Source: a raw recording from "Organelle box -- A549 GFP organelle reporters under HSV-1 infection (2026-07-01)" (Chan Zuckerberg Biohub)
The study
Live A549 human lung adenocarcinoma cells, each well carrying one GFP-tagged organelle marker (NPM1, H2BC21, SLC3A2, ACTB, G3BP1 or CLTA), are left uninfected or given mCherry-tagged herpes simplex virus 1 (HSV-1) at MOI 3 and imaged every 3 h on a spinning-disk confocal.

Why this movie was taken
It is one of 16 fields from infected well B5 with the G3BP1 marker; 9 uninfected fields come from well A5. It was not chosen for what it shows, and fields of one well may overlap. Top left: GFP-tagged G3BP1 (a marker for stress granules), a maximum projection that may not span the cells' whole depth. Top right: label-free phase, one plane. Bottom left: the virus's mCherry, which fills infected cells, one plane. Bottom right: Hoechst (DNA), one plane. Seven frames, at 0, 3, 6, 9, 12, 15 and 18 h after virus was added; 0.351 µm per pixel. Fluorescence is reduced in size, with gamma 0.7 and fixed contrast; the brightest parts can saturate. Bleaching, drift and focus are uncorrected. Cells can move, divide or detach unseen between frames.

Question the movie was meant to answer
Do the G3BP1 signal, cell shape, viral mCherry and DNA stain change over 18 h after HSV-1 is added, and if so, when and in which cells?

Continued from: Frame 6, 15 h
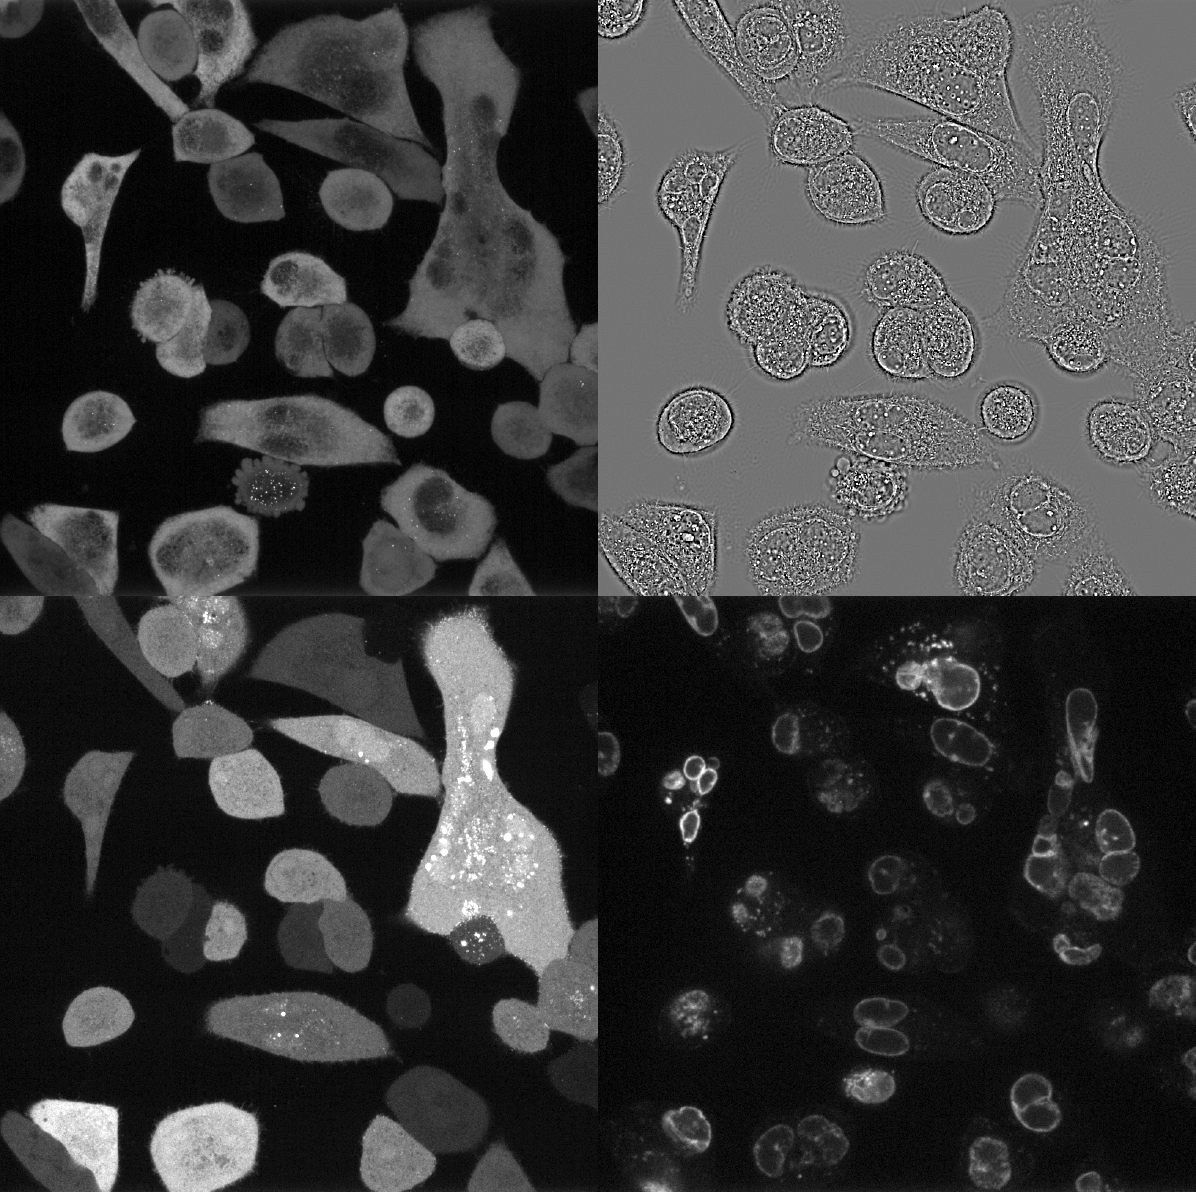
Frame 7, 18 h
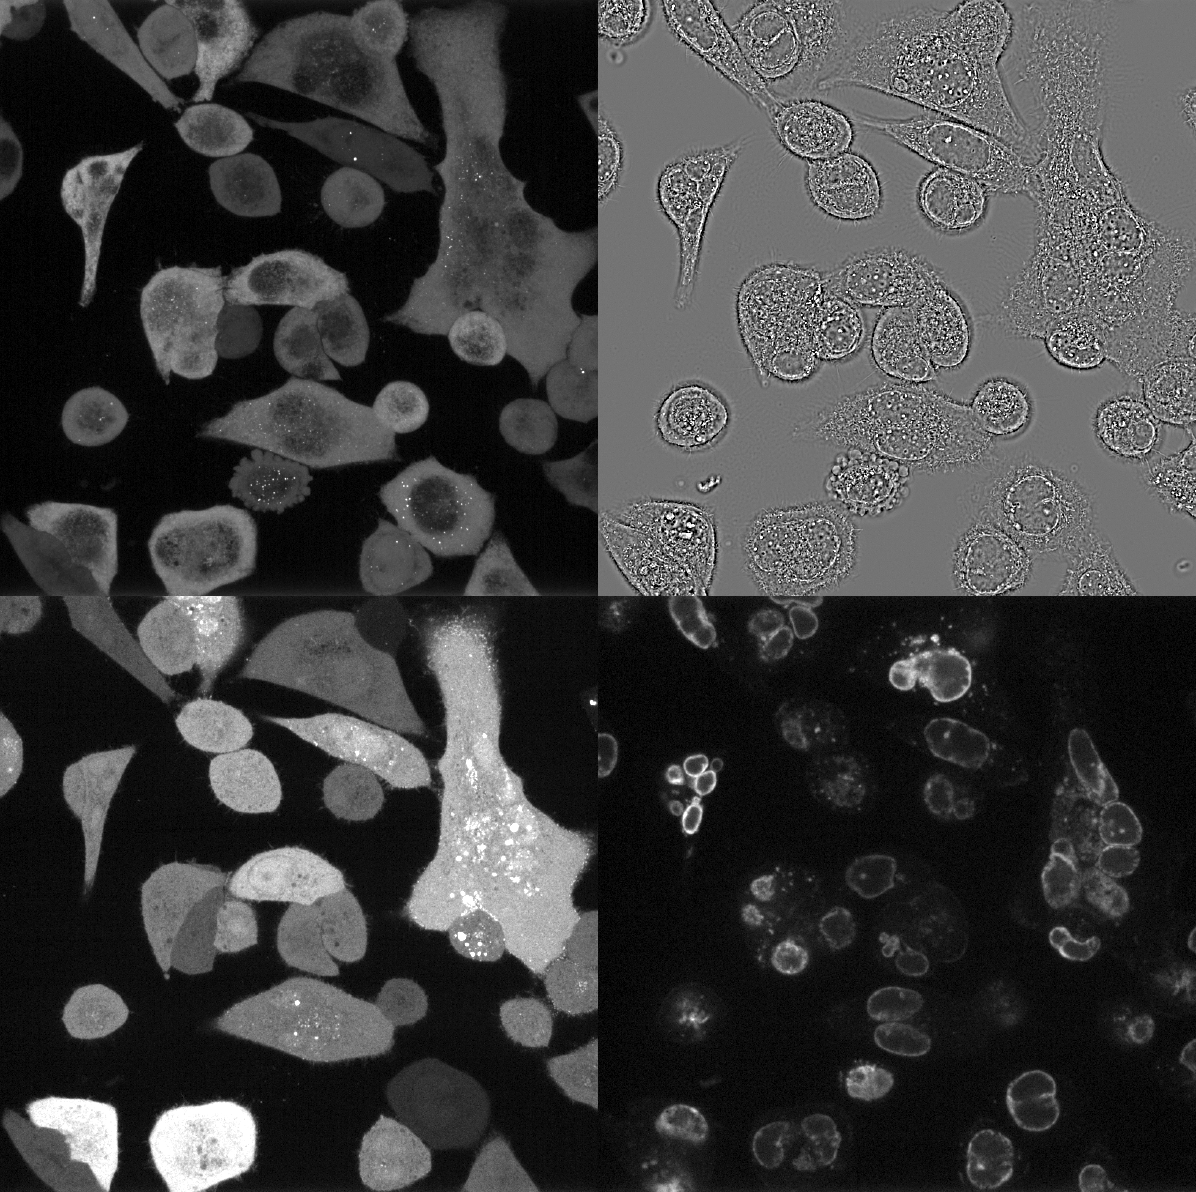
Viral expression continues to rise in the late-starting cells. mCherry rises about fourfold in two of the small round cluster, in the dim member of the neighbouring pair and in the shrunken sphere, and faintly fills a round cell beside the large lobed-nucleus cell near the top. The pair now match in reporter, but the boundary between them persists, so later expression is likelier than fusion. One clustered cell also smooths its blebs and spreads, so rounding here was partly reversible.

The G3BP1 foci around the double nucleus near the lower edge grow larger and brighter. That cell's mCherry has stayed at a low plateau since 12 h while the other late cells climbed, which would fit translation arrest limiting viral protein synthesis, or simply scarce viral antagonists. Few Hoechst puncta accompany the foci, so stress granules are plausible; another G3BP1 assembly is possible. Smaller foci now also appear in strongly expressing cells, including the syncytium, the binucleate spindle and the elongated cell. Most of their G3BP1 is still diffuse, so suppression may persist but is no longer complete, and high reporter does not exclude foci.

The syncytium's nuclei gather more tightly, probably by cytoskeletal transport. The blebbing cell keeps its foci and stays mCherry-negative, and most cells remain attached at 18 h.

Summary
HSV-1 delivers its DNA to the nucleus, where viral genes are expressed and genomes replicated. The host can respond by halting translation and condensing G3BP1 with stalled mRNA, a response HSV-1 is known from other work to oppose (PMC4810271). At 0 h these A549 cells were mostly flat, with diffuse G3BP1 and some pre-existing nuclear defects. They began contracting slightly by 3 h, and most had rounded or narrowed by 6 h, when reporter was detectable in only a few; uninfected cells kept spreading. Between 6 and 9 h at least three cells at the right became one syncytium, while reporter appeared in many others. Expression then rose through 18 h, reaching slow cells last. From 9 h, chromatin increasingly formed nuclear rims, probably displaced by replication compartments. G3BP1 dimmed and stayed mostly diffuse in strongly expressing cells, consistent with viral suppression until 15 h. Foci were clearest in a reporter-negative blebbing cell and, from 15 h, a weakly expressing cell; by 18 h smaller foci also appeared in strong expressers. Most cells remained attached, and a few partly respread.

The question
Yes, all four readouts change. Shape changes first: cell cover falls from 72% at 0 h to 53% at 6 h and 47% at 9 h, in reporter-positive and reporter-negative cells, while two uninfected fields rise from 48–60% at 0 h to 86–89% by 18 h. mCherry is faint in a few cells at 6 h, widespread at 9 h and present in nearly every cell by 18 h. Hoechst rims appear at 9 h and mark about 60% of measured nuclei at 12–18 h, against 6–17% in the uninfected fields. G3BP1 shows no general granule response: foci appear at 6–9 h in a few cells, persist in the blebbing cell, arise in another at 15 h and spread to more at 18 h. Mean G3BP1 brightness over cells falls 40% by 18 h, against 6–16% uninfected, so bleaching explains only part. The 0, 6, 9, 15 and 18 h frames show this best. Contraction, rims and reporter go with the infected well, but one well per condition cannot separate virus from its inoculum, and foci are not proven stress granules.

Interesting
1. At least three cells fused between 6 and 9 h, yet a touching neighbour stayed separate through 18 h despite expressing reporter. Only one partner had clear reporter before fusion, and it was nearly even afterwards. Fusion is quite certain, its viral cause probable. Since many wild-type HSV-1 strains fuse cells little, a syncytial variant or unusual receptor levels are possible. Sequence gB, gK and UL20, block gD or nectin-1, and image every few minutes.

2. Until 15 h, G3BP1 foci favoured cells with little or no reporter; at 18 h the syncytium and other strong cells gained them too. In one cell reporter stalled at a low level from 12 h and foci then appeared. Low antagonist levels might permit granules, or translation arrest might limit expression, but a second blebbing cell lost its foci and then expressed reporter, so the state can reverse. Confidence is low, from few cells. Stain for PABP, eIF3 and ICP4, test whether cycloheximide dissolves the foci, and compare PKR-knockout cells and ICP34.5 or vhs mutants.

3. A cell with condensed DNA at 6 h became three bodies at 9 h, then one multinucleate cell that expressed reporter by 12 h. This suggests tripolar mitosis with failed separation; infection's role is unknown. Confidence is moderate given the 3 h gaps. Image tubulin and chromatin rapidly in infected and uninfected cells.

